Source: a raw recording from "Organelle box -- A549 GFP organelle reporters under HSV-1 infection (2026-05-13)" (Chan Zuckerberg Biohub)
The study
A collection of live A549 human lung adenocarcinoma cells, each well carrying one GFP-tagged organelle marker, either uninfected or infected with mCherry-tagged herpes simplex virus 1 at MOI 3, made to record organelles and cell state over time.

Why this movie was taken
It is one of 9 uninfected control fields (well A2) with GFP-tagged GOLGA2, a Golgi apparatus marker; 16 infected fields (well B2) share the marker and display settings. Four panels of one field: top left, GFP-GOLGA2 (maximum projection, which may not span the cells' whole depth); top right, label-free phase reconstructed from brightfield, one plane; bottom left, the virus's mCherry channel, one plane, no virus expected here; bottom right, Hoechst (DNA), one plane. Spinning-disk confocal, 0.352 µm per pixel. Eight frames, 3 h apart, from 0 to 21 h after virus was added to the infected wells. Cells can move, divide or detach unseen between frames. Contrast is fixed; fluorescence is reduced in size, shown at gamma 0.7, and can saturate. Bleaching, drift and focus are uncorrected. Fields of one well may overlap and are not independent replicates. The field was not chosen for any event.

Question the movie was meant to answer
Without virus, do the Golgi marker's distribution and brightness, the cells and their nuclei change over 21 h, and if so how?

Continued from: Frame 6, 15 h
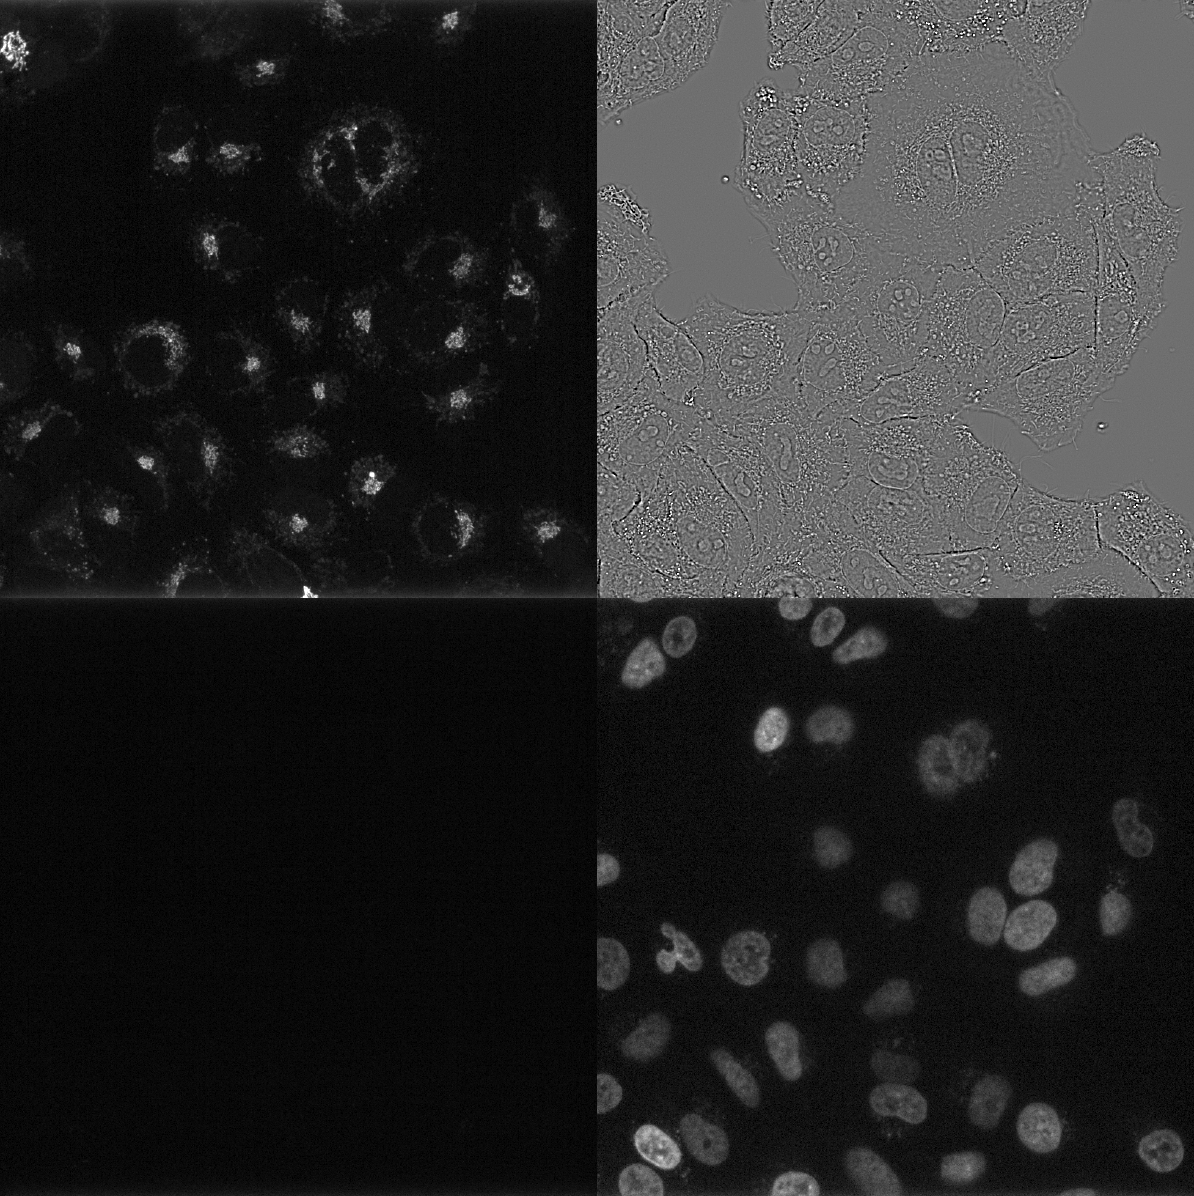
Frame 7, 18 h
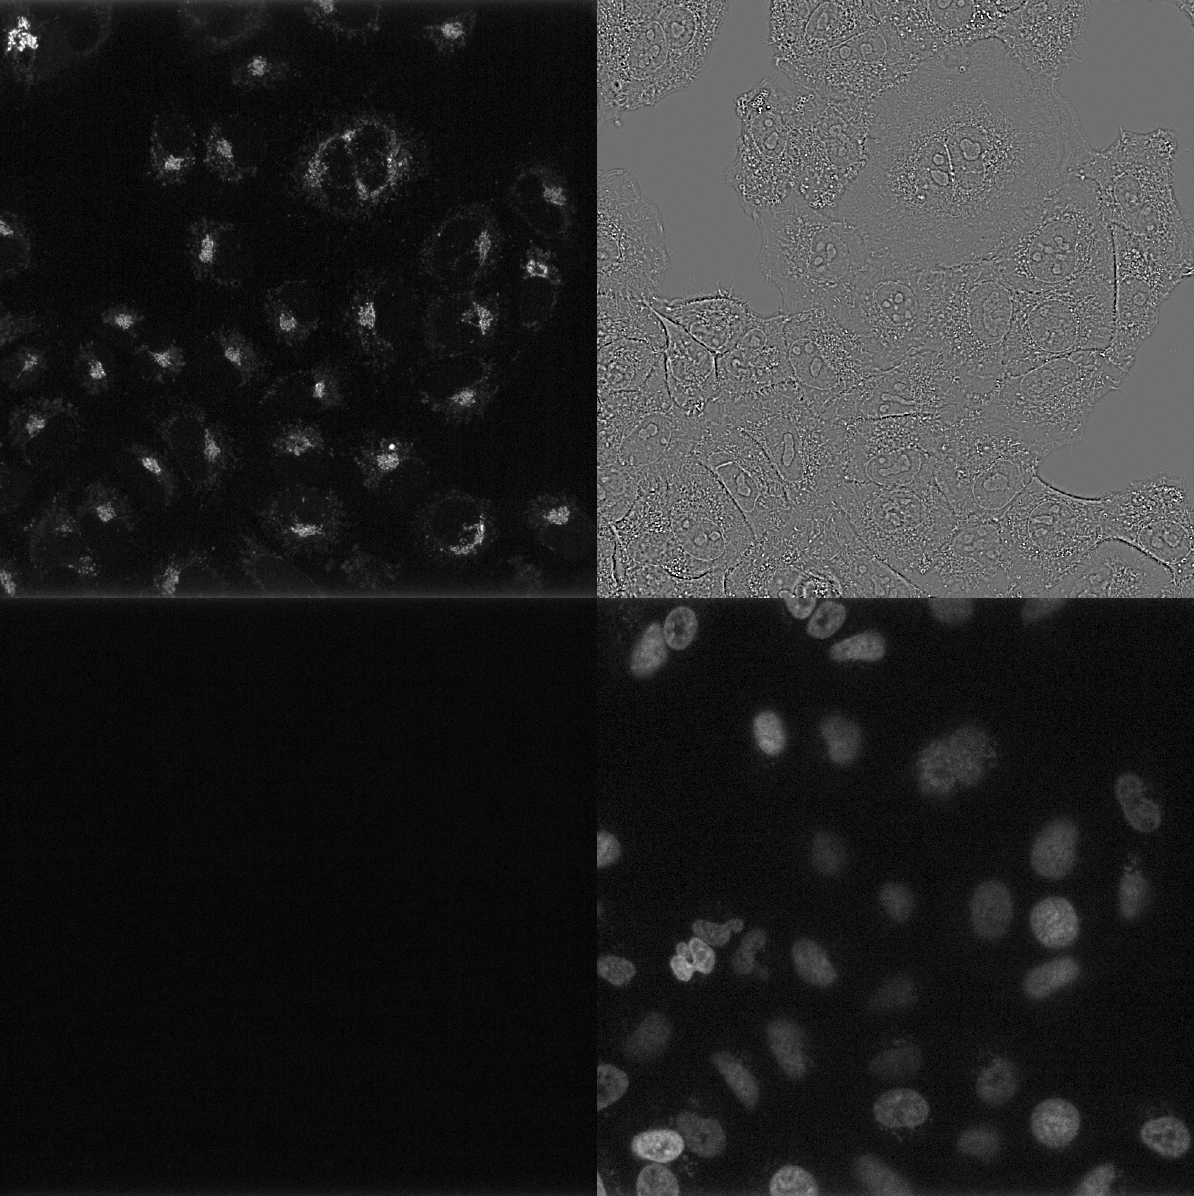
The cell whose Golgi had spread into a near-ring has very probably divided, which supports the G2 reading over simple flattening. Its large round nucleus is gone, and two smaller, dim nuclei lie near its place, one lobed with a narrow tail and the other curved with a small piece near its end. Each probable daughter has one compact juxtanuclear GOLGA2 cluster, so the Golgi was again shared and regathered within 3 h.

The nuclei are lobed like those of the abnormal pair at 6 h, although not bright, suggesting another division with missegregated or poorly gathered chromosomes. A549 cells are aneuploid, and strong imaging light can itself disturb mitosis in other human cells (PMC10620154); neither cause is shown here. The older deeply lobed sister now lies beside them, recognisable by the small Golgi still held in the hollow of its nucleus. That nucleus is brighter and has more lobes but has not shrunk, and the cell remains attached, so death is not evident. With three misshapen nuclei crowded together, the pairing is less secure than in the earlier divisions.

The binucleate cell keeps GOLGA2 around and between its nuclei, but the once continuous ring now looks more like clustered puncta. mCherry stays empty, so these nuclear defects and Golgi rearrangements arise without detectable virus.

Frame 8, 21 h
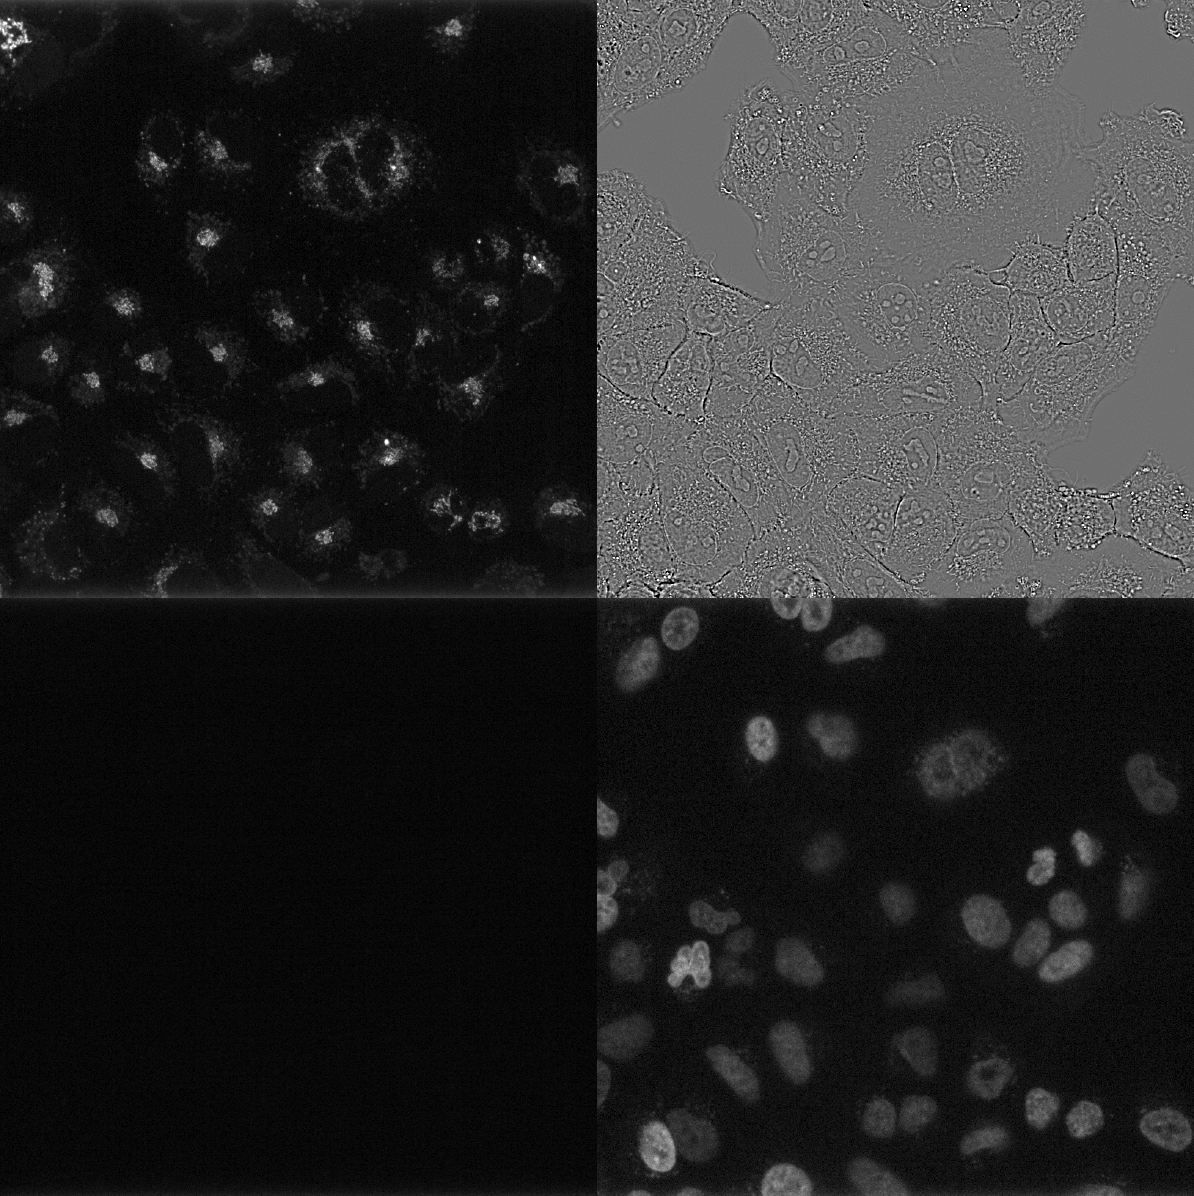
Four cells have very probably divided in this interval, the busiest burst of the movie, and their daughters show Golgi reassembly at different stages. Toward the right of the island, two neighbouring large nuclei have been replaced by two pairs. One pair is smooth, with GOLGA2 already mostly gathered. The other is small, bright and irregular, with GOLGA2 in several pieces, as expected soon after mitosis. Near the lower edge, another pair sits in contracted, granular cells with branched or ring-like GOLGA2 over small nuclei; its probable mother had a GOLGA2 arc along about a third of the nucleus at 18 h, which may be mild G2 loosening. The fourth pair has compact Golgi. The other three mothers had an ordinary one-sided Golgi at 18 h, so wide spreading was not visible before most of these divisions, though a short G2 change could fall between frames.

The older lobed sister's nucleus stays bright and deeply divided, and the curved nucleus from the 18 h pair now appears as two faint bodies beside one Golgi, perhaps lobes joined outside the plane. Both cells keep compact Golgi. The binucleate cell has not divided, and its GOLGA2 is now a loose perinuclear zone of puncta.

mCherry stays empty. Over 21 h, uninfected cells mainly redistribute GOLGA2 transiently around division, without field-wide dispersal. The typical cell's GOLGA2 signal is about a third weaker than at 0 h, which bleaching, focus or dilution by growth could cause.

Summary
GOLGA2 marks the cis-Golgi, a ribbon usually held beside the nucleus by microtubule motors and, as known from other cells, unlinked in G2 and disassembled for mitosis. At 0 h most cells have a compact juxtanuclear Golgi, while a rounded, probably mitotic cell has only faint puncta and condensed DNA. By 3 h its probable daughters each have a compact Golgi. Further probable divisions fall between 3 and 6, 6 and 9, 9 and 12, and 15 and 18 h, then about four between 18 and 21 h. Mothers and daughters are paired by position because no division was caught from start to finish. At 21 h two new pairs still have fragmented or branched GOLGA2, while others have already gathered it. Two probable divisions (by 6 h and by 18 h) gave misshapen nuclei, yet those daughters stayed attached and formed compact Golgi. Migration and division shrink the cell-free area from about 44% to 13% of the field. One large, apparently binucleate cell did not divide, and its bright perinuclear GOLGA2 ring became a dimmer zone of puncta.

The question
Partly answered. Without virus, GOLGA2 distribution changes mainly around division: dispersed at 0 h, regathered at 3 h, spread into a near-ring at 15 h in a cell that probably divided by 18 h, and fragmented in new daughters at 21 h. Most other Golgi remain compact, with no field-wide dispersal. Cells multiply and spread, and a few nuclei become lobed, so neither lobed nuclei nor a scattered Golgi in a single cell is specific to infection. mCherry stays empty except for one speck on a persistent bright GFP dot, seen at 0, 6, 9 and faintly 12 h. Brightness does fall: the typical cell's GOLGA2 signal drops by about a third, unevenly between cells, and another control field of this well shows a similar decline. Bleaching, focus, saturation, dilution by growth and cells entering or leaving are not separated, so this is not evidence of less protein. Median nuclear Hoechst falls to about a third of its 0 h value, with a sharp drop by 3 h, and cannot be read as DNA loss. This is one field, sampled every 3 h.

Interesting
1. Golgi spreading may precede some divisions. One cell with near-ring GOLGA2 at 15 h, and one with a broad arc at 18 h, probably divided within 3 h, suggesting G2 ribbon unlinking. Confidence is low: the other six probable mothers seen in interphase had an ordinary one-sided Golgi in the preceding frame, and the binucleate cell keeps a ring without dividing. Unlinking may be too brief or fine for 3 h sampling. Image every 5 min with a FUCCI or PCNA reporter.

2. Misshapen sister nuclei can persist or recover. The pair at 6 h is probably a mitotic error; one sister remains deeply lobed to 21 h while the other's nucleus becomes smooth and elongated, so Golgi reassembly appears not to require normal nuclear shape. Confidence in persistence is moderate and in the cause low. Film H2B with a lamin marker, with and without Hoechst and at lower light dose, to separate aneuploidy from imaging stress.

3. The binucleate cell's cytoplasm reorganises. Phase granules scattered through it at 0 h largely disappear from its outer cytoplasm by 15–21 h, without a clear increase beside the nuclei, while granules in the whole field do not decline. Loss and inward transport are both possible. Hoechst specks appear near its nuclei, but they also increase outside nuclei across this and another control field, so they are not special to this cell; lysosomal dye uptake is a guess. Absence of division is clear for 21 h, but arrest is uncertain. Test with EdU, p21 staining, LysoTracker and longer imaging.

